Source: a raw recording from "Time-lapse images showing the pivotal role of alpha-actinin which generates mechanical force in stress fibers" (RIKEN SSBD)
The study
The authors reduce the actin crosslinker alpha-actinin in mouse C2C12 myoblasts with an shRNA against all four isoforms and compare them with cells expressing a non-targeting shRNA. The dataset holds confocal time-lapse of stress fibers, FRAP of GFP-actin, and phase-contrast migration movies on glass or 2.3 kPa polyacrylamide gel.

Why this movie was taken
It is one of several recordings for a single-cell migration assay, here knockdown cells (not knockouts) seeded sparsely on fibronectin-coated glass and grown overnight. Grey is phase contrast (Nikon BioStation IM, 37 C, 5% CO2); there is no fluorescence, so neither alpha-actinin nor stress fibers are labelled. Single panel, 353 x 265 µm, 0.441 µm per pixel; 25 frames, 10 min apart, 0 to 240 min. No stimulus or drug is recorded. Seven focal planes 2 µm apart were taken; the sharpest overall is shown throughout. Contrast is fixed, so bright halos can clip, and drift is not corrected. Whole-field brightness changes are probably instrumental, and stationary blurred rings probably out-of-focus material or optics (both inferred).

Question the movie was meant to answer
How do single myoblasts with reduced alpha-actinin move and change shape on glass over 4 h, for comparison with control cells and with the soft gel?

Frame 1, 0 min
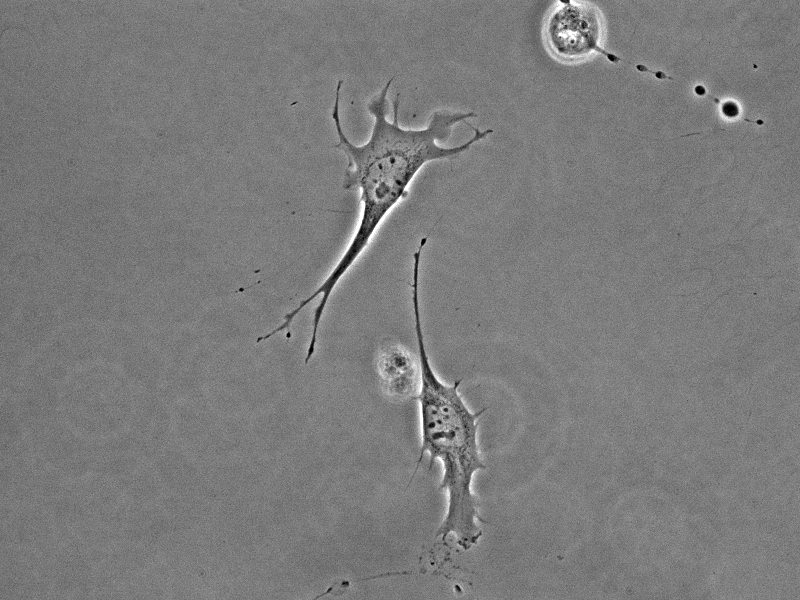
These mouse myoblasts crawl by pushing actin-rich protrusions forward, gripping fibronectin through integrin adhesions, and pulling the body and rear along with myosin contraction. In other adherent cells, alpha-actinin crosslinks actin in stress fibers and links filaments to adhesions, so lowering it should alter how force is built, held and released. The movie asks how that affects shape and movement on rigid glass, though one knockdown recording cannot isolate the effect without control cells.

After overnight growth, two well-spread cells are strongly polarised, each with an intact nucleus and dark nucleoli. The upper cell extends several pointed arms with thin lamellae between them, and opposite these a long, forked process; its concave edges suggest membrane under tension between a few anchored tips. The lower cell has a broad process at one end, and at the other a thin process ending in a small dense tip, probably a tail still held by adhesion. Which ends lead cannot be known from one frame.

A third cell has rounded up and trails a beaded strand, consistent with retraction that left its tether attached; division or dying are alternatives. The granular, halo-ringed body beside the lower cell is probably a loosely attached or dying cell.

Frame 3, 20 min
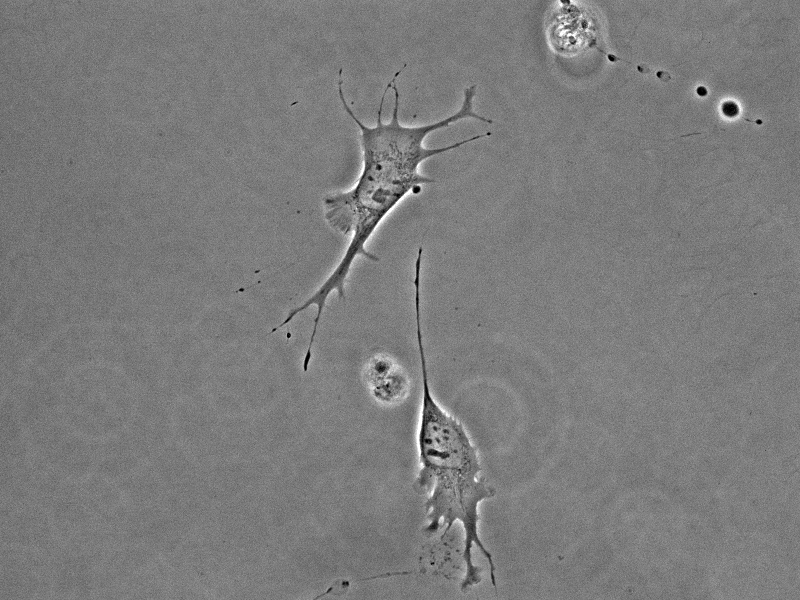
The lower cell is now visibly migrating: over 20 min its front gains roughly 20 µm and its nucleus follows by about 6 µm, while the tail tip slides forward only about 5 µm as the tail base thins. This settles the broad end as the front. Advance is uneven: the front splits into narrow branches while a ragged lamella spreads beside them, probably because actin pushes and membrane retracts at separate sites.

The upper cell is changing shape more than travelling. Lamellae between its arms withdraw, leaving thin, still-anchored strands, while spikes on its flank give way to a ribbed fan beside the nucleus, probably Arp2/3-driven. One tip of its forked process retracts while the other holds, so adhesions release separately.

The rounded cell produces a pale, swelling bleb and loses its crisp halo, favouring dying over division. The granular body turns and shifts away from its neighbour, supporting loose attachment. Without controls, none of this can be assigned to alpha-actinin loss.

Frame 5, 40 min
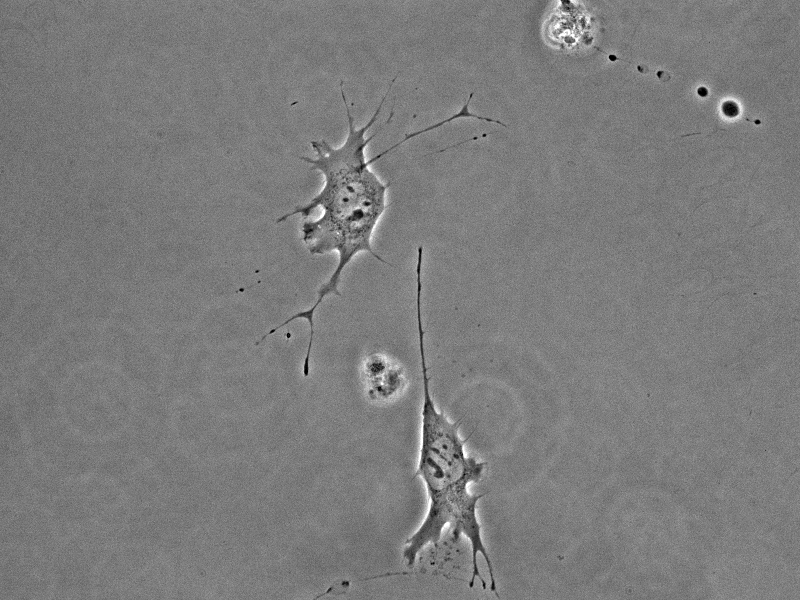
The upper cell has now committed to a direction. The flank that grew the fan has become its front, and its nucleus follows by about 13 µm. The fan first spreads into separate lobes, then by 40 min gives way to ragged lamella and pointed spikes, so protrusion there is still unstable. The opposite side pulls in mostly during the last 10 minutes: one arm thins to a long retraction strand, while another is left on the glass with no visible link to the body. Probably myosin pulled the rear in while distal adhesions held and the membrane thinned or broke between them. In the forked process, the tip that had retracted now extends again.

In the lower cell, the nucleus moves about 10 µm forward while its leading tips barely advance. A second branch grows about 20 µm beside the first, splitting the front. The tail tip no longer slides, so the tail lengthens.

The rounded cell loses its bleb and becomes irregular, further supporting death.

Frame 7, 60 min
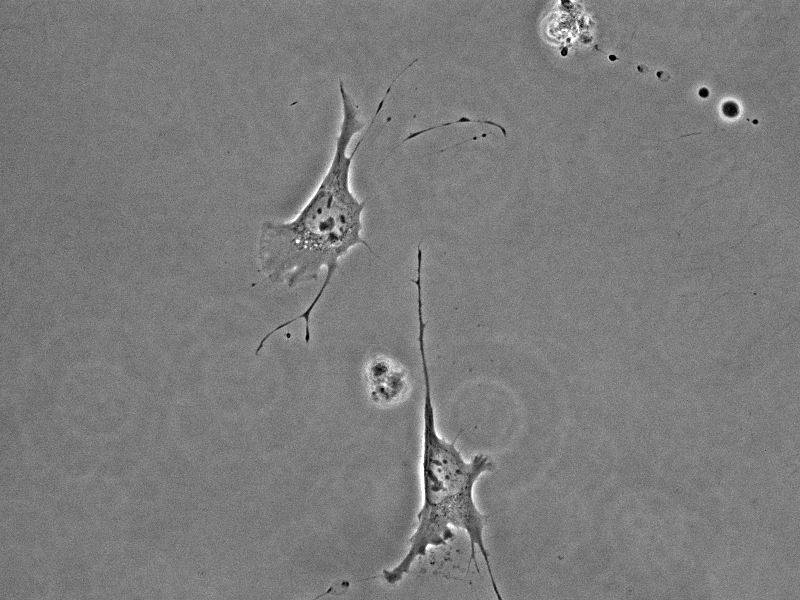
The upper cell now concentrates protrusion into one broad front, clearing up the competing spikes seen earlier. Flank spikes withdraw by 50 min, and by 60 min the lobed fan has spread into a thin, continuous lamella. The nucleus barely moves at first, then shifts roughly 10 µm or more toward it, so protrusion leads and body translocation follows. Bright vesicles between nucleus and fan may be macropinosomes, though phase contrast cannot identify them.

Behind, two arms merge into a tapered tail. The long retraction strand loses its clear link to the body and relaxes into a smooth arc, suggesting its tension was released. One tip of the forked process retracts about 14 µm while the other holds.

The lower cell slows: its nucleus advances only about 5 µm and its tail tip stays put. One front branch extends about 11 µm, while the other thins to strands, one reaching out of view. Flank lamellae come and go, so its front remains divided.

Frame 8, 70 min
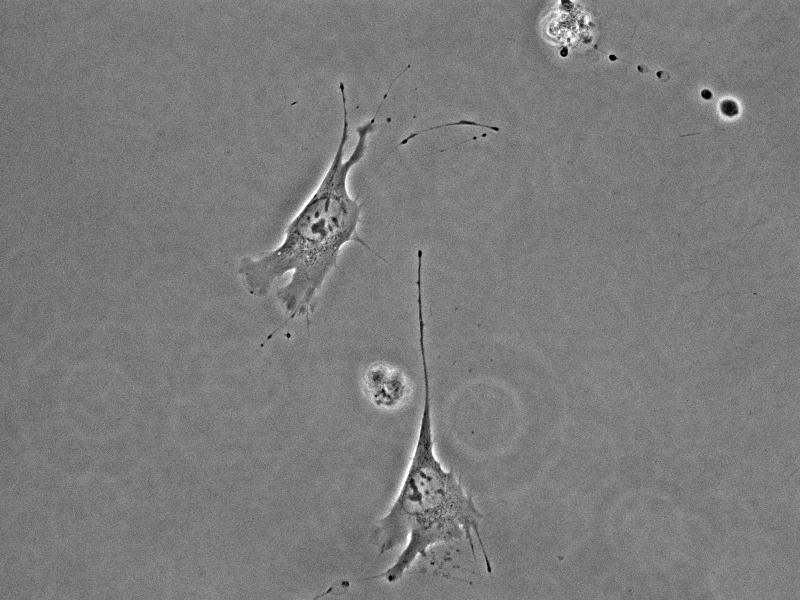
The lower cell is resolving its divided front. The branch that had thinned to strands retracts by at least 13 µm, bringing its dense tip back into view, and the flank ruffle collapses to a ragged edge. The other branch holds its tip while new lamella spreads beside it, and the nucleus moves about 12 µm, mostly forward and toward that side. Probably the losing branch's adhesions let go, leaving traction from the held side to bias the body. The tail tip slides only about 3 µm and forms a dense bulb, so rear release still lags.

The upper cell shows the reverse: its continuous fan splits into two lobes around a cleft, one spreading along the forked process, whose distal arms thin to beaded strands. Its nucleus barely moves, so protrusion again outruns translocation. The bright vesicles largely disappear, as shrinking macropinosomes would, though a focus change could also hide them. The merging of its rear arms was temporary: one is now a thin strand, the other a broader arm.

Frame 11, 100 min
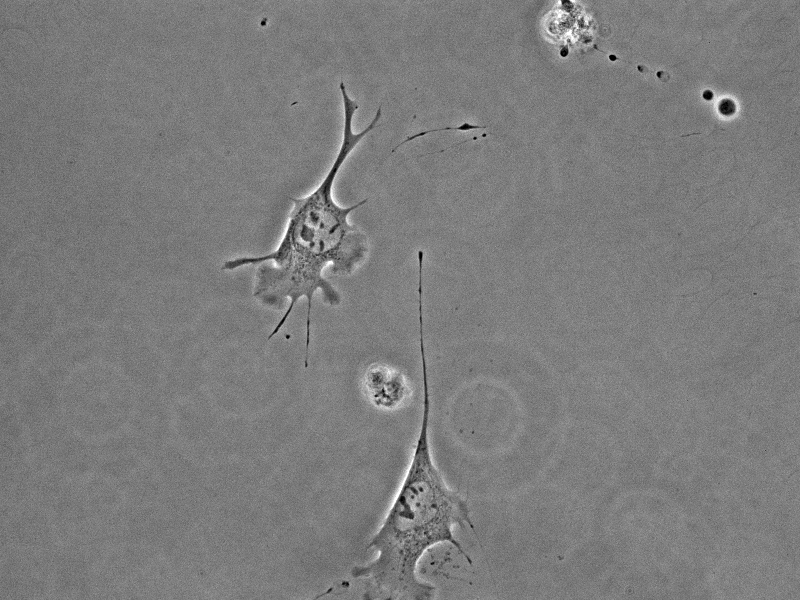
The upper cell loses its single front and becomes multipolar, so its commitment to one direction, noted at 40 and 60 min, proves temporary. Within 10 minutes its two-lobed fan collapses into several narrow arms, probably because lamella retracts between sites that still adhere. A ruffle then appears on the flank beside the nucleus and fades, and by 100 min new fans have spread on both sides of the body while old arms remain as thin strands. With protrusions pulling in competing directions, the nucleus shifts only about 4 µm. Behind it, the two arms merge into one stalk that forks about 15 µm further out; both tips remain extended.

The lower cell instead consolidates. Its flank lamella collapses to a smooth concave edge while the winning branch extends; a side fan appears at 90 min but is lost, and by 100 min one broad lamella fills the front as it leaves view. The nucleus first hesitates, then advances, netting about 7 µm. The tail tip holds, so rear release still limits travel.

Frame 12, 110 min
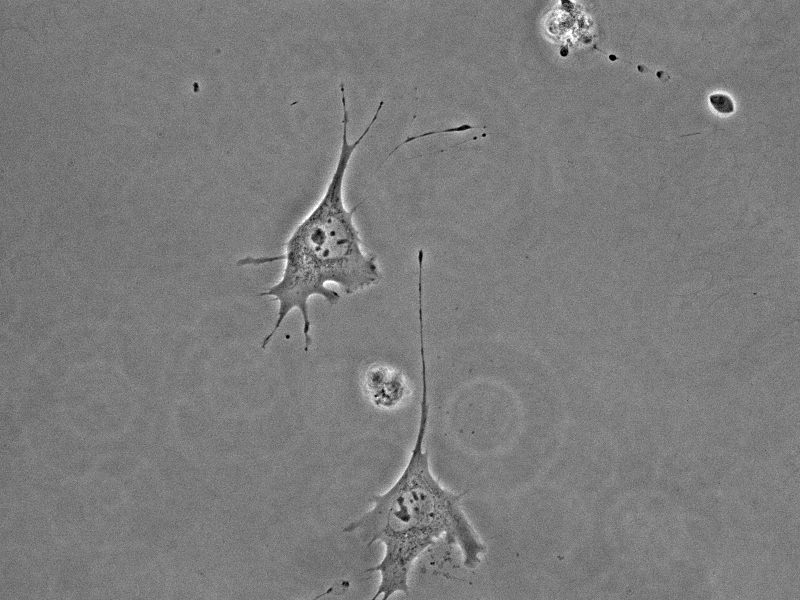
The upper cell begins to choose between its two new fans, easing the competition seen at 100 min. The fan on the side facing the lower cell's tail joins the body as a broad wedge and advances roughly 8 µm; the opposite one collapses into short spikes. The nucleus moves about 5 µm toward the survivor, suggesting that traction there now exceeds the opposing pull. Older arms respond individually: one front arm shortens about 8 µm while its neighbour lengthens slightly. In the rear fork, membrane retreats from the branch point and both branches thin, yet their tips hold, consistent with tension borne by small distal adhesions.

The lower cell's consolidation was temporary. Its broad front lamella retracts into a narrower, spiked process as a flank arm thickens into a rival protrusion. The nucleus stalls and the tail tip stays fixed, probably because protrusive forces now diverge.

Along the dying cell's trail, two droplets are replaced by one lens-shaped body; these remnants may have fused.

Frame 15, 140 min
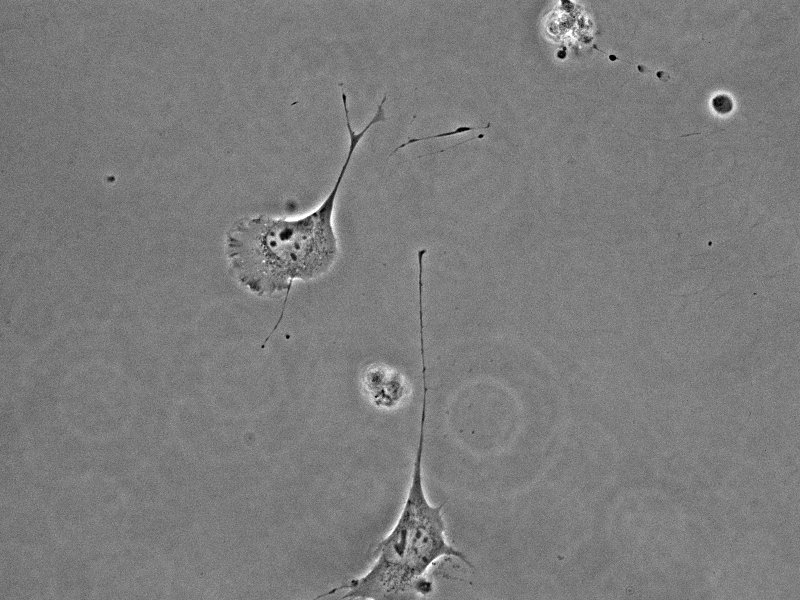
The upper cell repolarises and makes its fastest move so far. The choice inferred at 110 min does not last: the fan facing the neighbour's tail spreads thin by 120 min, then collapses by 130 min, leaving short spikes. A ragged protrusion then competes with a small ruffle on the opposite flank. By 140 min that flank has one broad, ribbed lamella, most old arms are gone, and the nucleus jumps about 17 µm toward it after little net movement. Probably release of opposing adhesions let stored tension and new traction pull the body together. Bright vesicles reappear beside these fans, clearest at 120 min, suggesting macropinocytosis linked to them. The fork made from the old rear arms now serves as the tail; its stalk thins, yet its tips hold and briefly form small lamellae in turn.

The lower cell loses its rival flank arm, and its nucleus advances about 14 µm, then stalls in the last 10 minutes. Its tail tip stays fixed, so the tail lengthens: rear release remains limiting.

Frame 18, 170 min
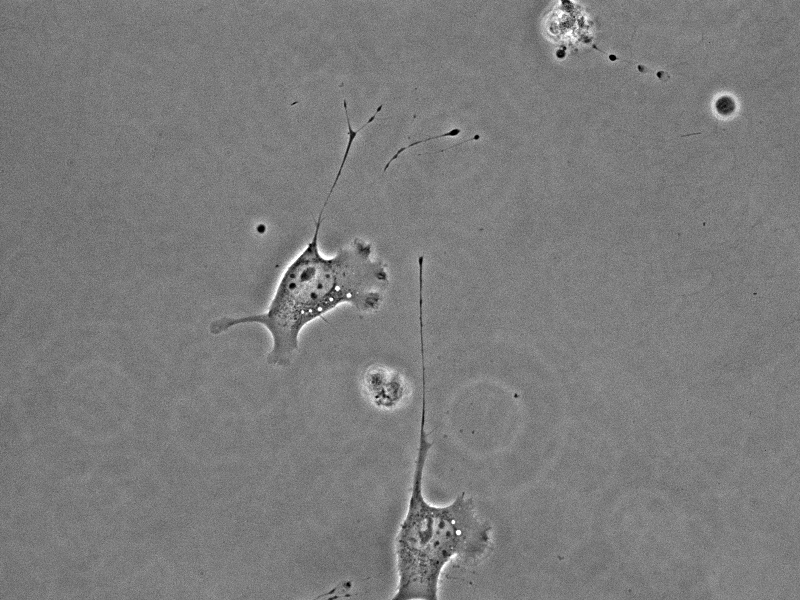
The upper cell keeps its newly chosen front for less than 30 min: active protrusion moves stepwise around its edge. The ribbed lamella shifts along the flank by 150 min, then by 160 min its older sector collapses to spikes while a fan opens on the side facing the neighbour's tail. By 170 min that fan carries three dense ruffles, with two blunt processes opposite. Probably actin assembly spreads laterally as the older lamella retracts. The nucleus follows each turn, moving about 20 µm net. Bright vesicles enlarge near successive fans, strengthening the macropinocytosis interpretation. The tail stalk thins to a thread, but its fork stays anchored.

The lower cell also reorients. Its nucleus advances slightly, then shifts about 14 µm sideways and back toward the tail as a flank fan grows. One front arm loses its visible link by 170 min, leaving fragments, so lost forward anchorage probably favours the turn. Its tail tip slides only about 3 µm, while a small lamella forms along the shaft.

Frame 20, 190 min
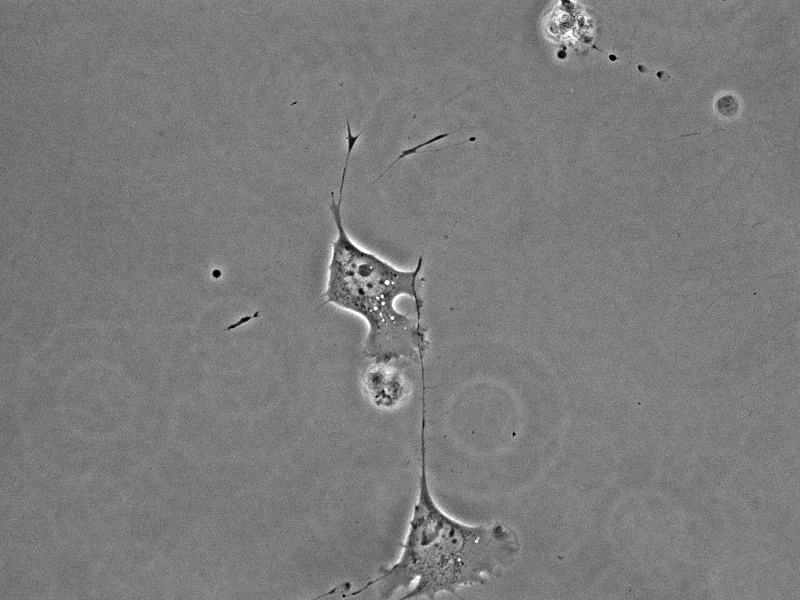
The upper cell persists with the fan facing its neighbour's tail until it makes contact. By 180 min the separate ruffles have spread into one broad, scalloped lamella, and the nucleus follows about 18 µm. Of the two opposing processes, one merges into the body; the other thins, then leaves a fragment about 15 µm long on the glass by 190 min, so traction probably broke its membrane before its adhesion let go. The rear fork, by contrast, gives way: both its branches draw back by about 10 to 15 µm and are stubs by 190 min, so most of their tip adhesions have released while the stalk still holds.

At 190 min the fan has reached the neighbour's tail and split around a rounded gap. One arm meets the tail near its tip, bowing it slightly toward the upper cell, which suggests adhesion and pulling; another lamella touches the granular body and ruffles at the tail. The nucleus slows to about 7 µm, perhaps from contact inhibition or divided traction.

The lower cell extends its flank fan roughly 12 µm with little nuclear movement. Its tail loses the shaft lamella and thins, tip still fixed. A strand again links it to the front-arm remnants, so that arm's loss at 170 min was not certain.

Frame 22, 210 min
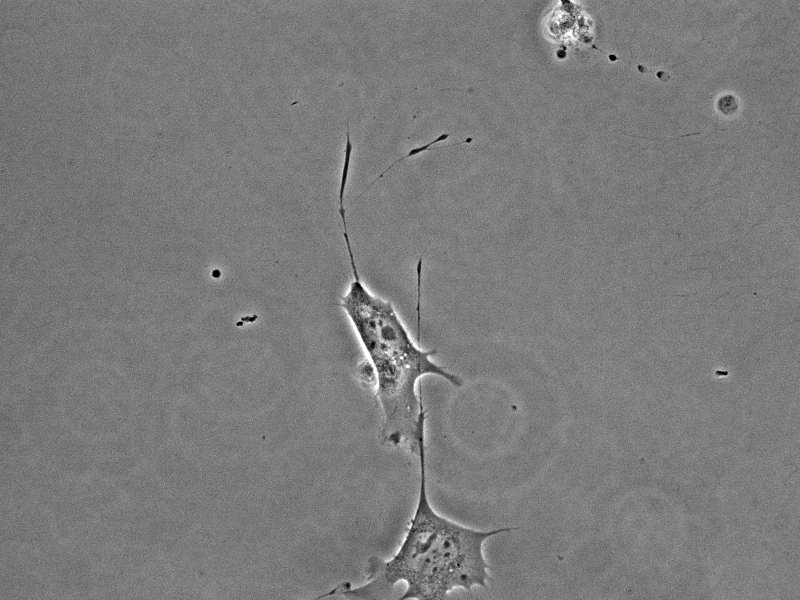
The upper cell does not turn away after contact. It crosses its neighbour's tail and makes one of its largest moves, which weakens the contact-inhibition reading at 190 min. By 200 min its lamella spreads beyond the tail, which bows about 5 µm toward the cell; by 210 min the tail is straight again and the crossing lamella has shrunk to a narrow process. The front now runs along the tail toward the neighbour's body, possibly using it as a guide. The nucleus follows about 10 µm, then 20 µm. The rear fork is down to one small spindle at 200 min, with a blunt foot nearer the body; by 210 min the foot has collapsed and a thick strand roughly 30 µm long lies in their place, joined to the body only by a beaded thread. Probably the foot let go while the most distal adhesion held, leaving cytoplasm behind.

The front also wraps the granular body. A smaller part remains beside the cell, while granular material lies within the cell's outline, suggesting partial engulfment, though overlap is equally possible.

The lower cell's flank fan collapses to a spike and spiky concave edges, while its old front arm broadens again. Its nucleus barely moves and its tail tip holds, so its turn stalls.

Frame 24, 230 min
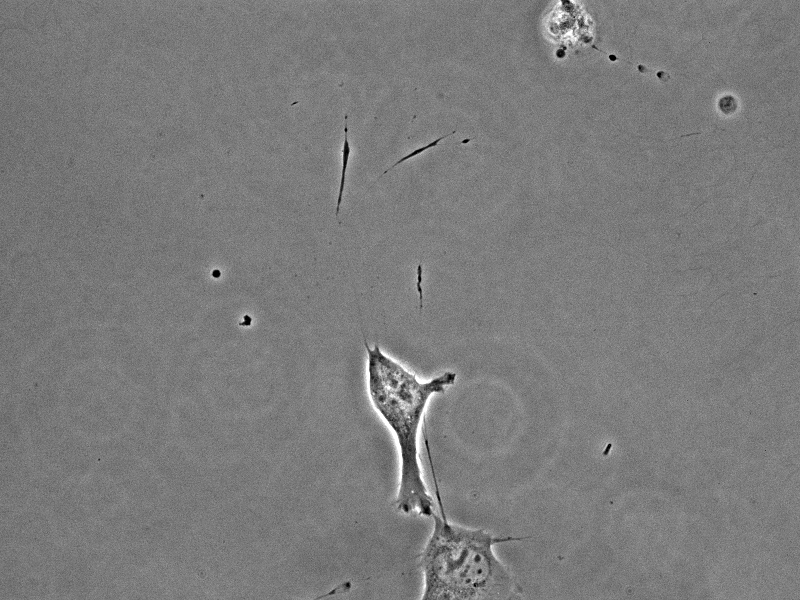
Both cells now free their rears by breaking them rather than sliding their adhesions forward. By 220 min the upper cell's stalk parts, leaving its distal strand, about 30 µm long, on the glass, and the nucleus advances about 16 µm, then about 11 µm. In the next 10 minutes the lower cell's tail breaks: its tip stays behind as a crumpled fragment, while the part still joined to the body swings and ends beside the upper cell. Pulling by the crossing cell may have contributed. The lower cell also loses its old front arm, and its nucleus, slow until then, moves about 14 µm away from the tail anchor as a thin flank lamella spreads. This supports rear anchorage as a limit on its travel; myosin tension probably outlasted the membrane before the distal adhesions failed.

The upper cell's front narrows to a column with a ruffled tip reaching the neighbour's shoulder, as its flank lamella collapses. The granular body is no longer visible outside it, which fits engulfment, though concealment or detachment remains possible.

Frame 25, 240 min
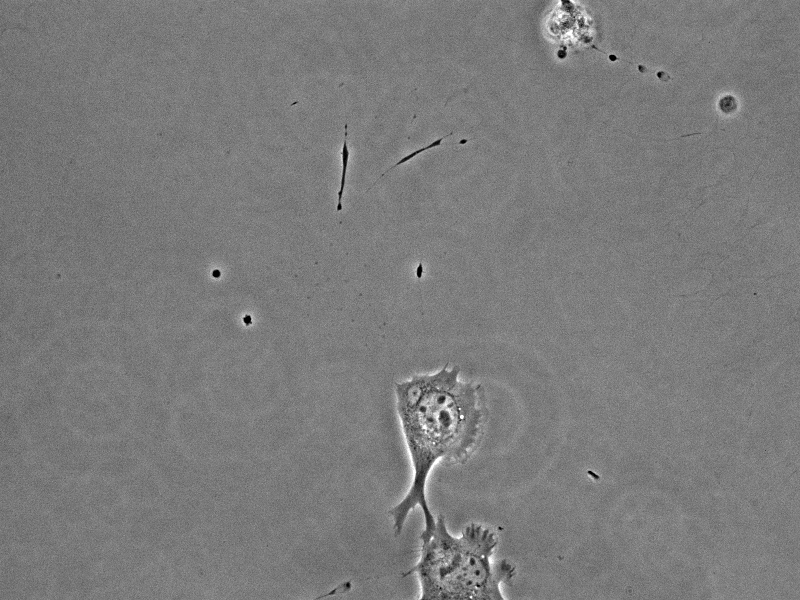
The upper cell repolarises once more, and contact with its neighbour no longer sets its direction. The short side process with a ruffled tip is replaced by a broad, scalloped lamella along that flank, and the nucleus jumps about 23 µm toward it as the old rear corner and its spikes pull in. The column that led at 230 min narrows and forks, one branch still touching the neighbour's shoulder, so the former front now resembles a tail. Loss of rear anchorage probably freed the body for this turn. A small round inclusion lies beside the nucleus, but a similar pale body was there at 210 min, on the side away from the granular body, so it is weak evidence of engulfment; a micronucleus or vacuole fits as well.

The lower cell loses its long side spike and the last strand of its tail, probably by retraction, and raises two ribbed ruffles while its nucleus hardly moves. Its abandoned tail tip shrinks from about 18 to 6 µm, suggesting retained tension, whereas the upper cell's abandoned strand keeps most of its length.

Over 4 h, protrusion stays active but fronts are short-lived and rears release late; only controls can tie this to alpha-actinin.

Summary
These myoblasts move by pushing out lamellae, gripping fibronectin and pulling the nucleus forward, but the rear must also let go. Phase contrast shows the shapes; the actin, integrin and myosin roles come from other work.

The upper cell turns from a many-armed shape (0 min) to one broad fan (60 min), then is multipolar by 100 min and changes front repeatedly. It contacts its neighbour's tail at 190 min and crosses it by 200 min. Its rear fork draws back to stubs by 190 min, its stalk breaks by 220 min, and it repolarises again by 240 min. Its nucleus nets roughly 105 µm, about 70 µm of it after 190 min.

The lower cell's nucleus nets roughly 60 µm. Its tail tip slides only about 9 µm by 190 min, so the tail stretches until it breaks by 230 min, leaving the tip behind. Its front splits, partly consolidates (100 min), then turns sideways (170–190 min).

A third cell, already rounded, blebs and degenerates, probably dying.

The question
Partly answered. On glass, these knockdown cells still polarise, protrude and travel, so the remaining alpha-actinin, or other crosslinkers, suffices for motility. Movement is episodic: fronts often last under 30 min (60, 100, 140, 170 and 240 min), and the nucleus follows in jumps. Shape alternates between fan-fronted and multi-armed, with long tails that thin and break at 220–230 min, leaving fragments visible at 240 min.

Whether speed, persistence or rear release differs from normal cannot be judged. A review proposes that fewer crosslinks put less force on adhesions and so speed migration (PMC11347286), but cell-to-cell spread is large. In two control recordings on glass, three nuclei net roughly 85, 30 and 15 µm; in two other knockdown recordings, one cell nets about 35 µm, another barely moves and a third rounds up. Shedding is not unique to knockdown: a control arm tip also pinches off a fragment. Here only two cells migrate, one partly out of view, they touch from 190 min, and knockdown level is not shown. Many more cells, and the soft gel, are needed.

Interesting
1. Abandoned fragments keep changing shape. The curved strand at 60 min straightens by 110 min, and one end later draws back. A shed arm shrinks steadily from about 15 µm (190 min) to 4 µm (240 min), and the lower cell's tail tip from about 18 to 6 µm in the last 10 min, yet the upper cell's stalk strand stays near 30 µm. Retained actomyosin could contract without a cell body. The shape change is clear, but passive recoil or adhesion loss is equally possible. Test with labelled actin and myosin, with and without blebbistatin.

2. Bright vesicles cluster between the nucleus and active fans (50–60, 120 and 150–220 min), and in the lower cell at 170–190 min, though the fans at 100 min have few. In mouse fibroblasts, closing ruffles form macropinosomes (PMC4689489), so ruffles may feed macropinocytosis and recycle membrane here. Moderately sure of the association, not the identity. Test by fluorescent dextran uptake, with and without EIPA.

3. The granular body disappears from view as the upper cell wraps and passes it (200–230 min). C2C12 myoblasts can engulf dead cells (PMC10684882), so clearance is plausible. Low confidence: the body may be hidden or detached. The round inclusion beside the nucleus at 240 min adds little, since a similar one is visible at 210 min away from the body and may be a micronucleus. Test with pHrodo-labelled dying cells, a DNA stain and confocal sections.

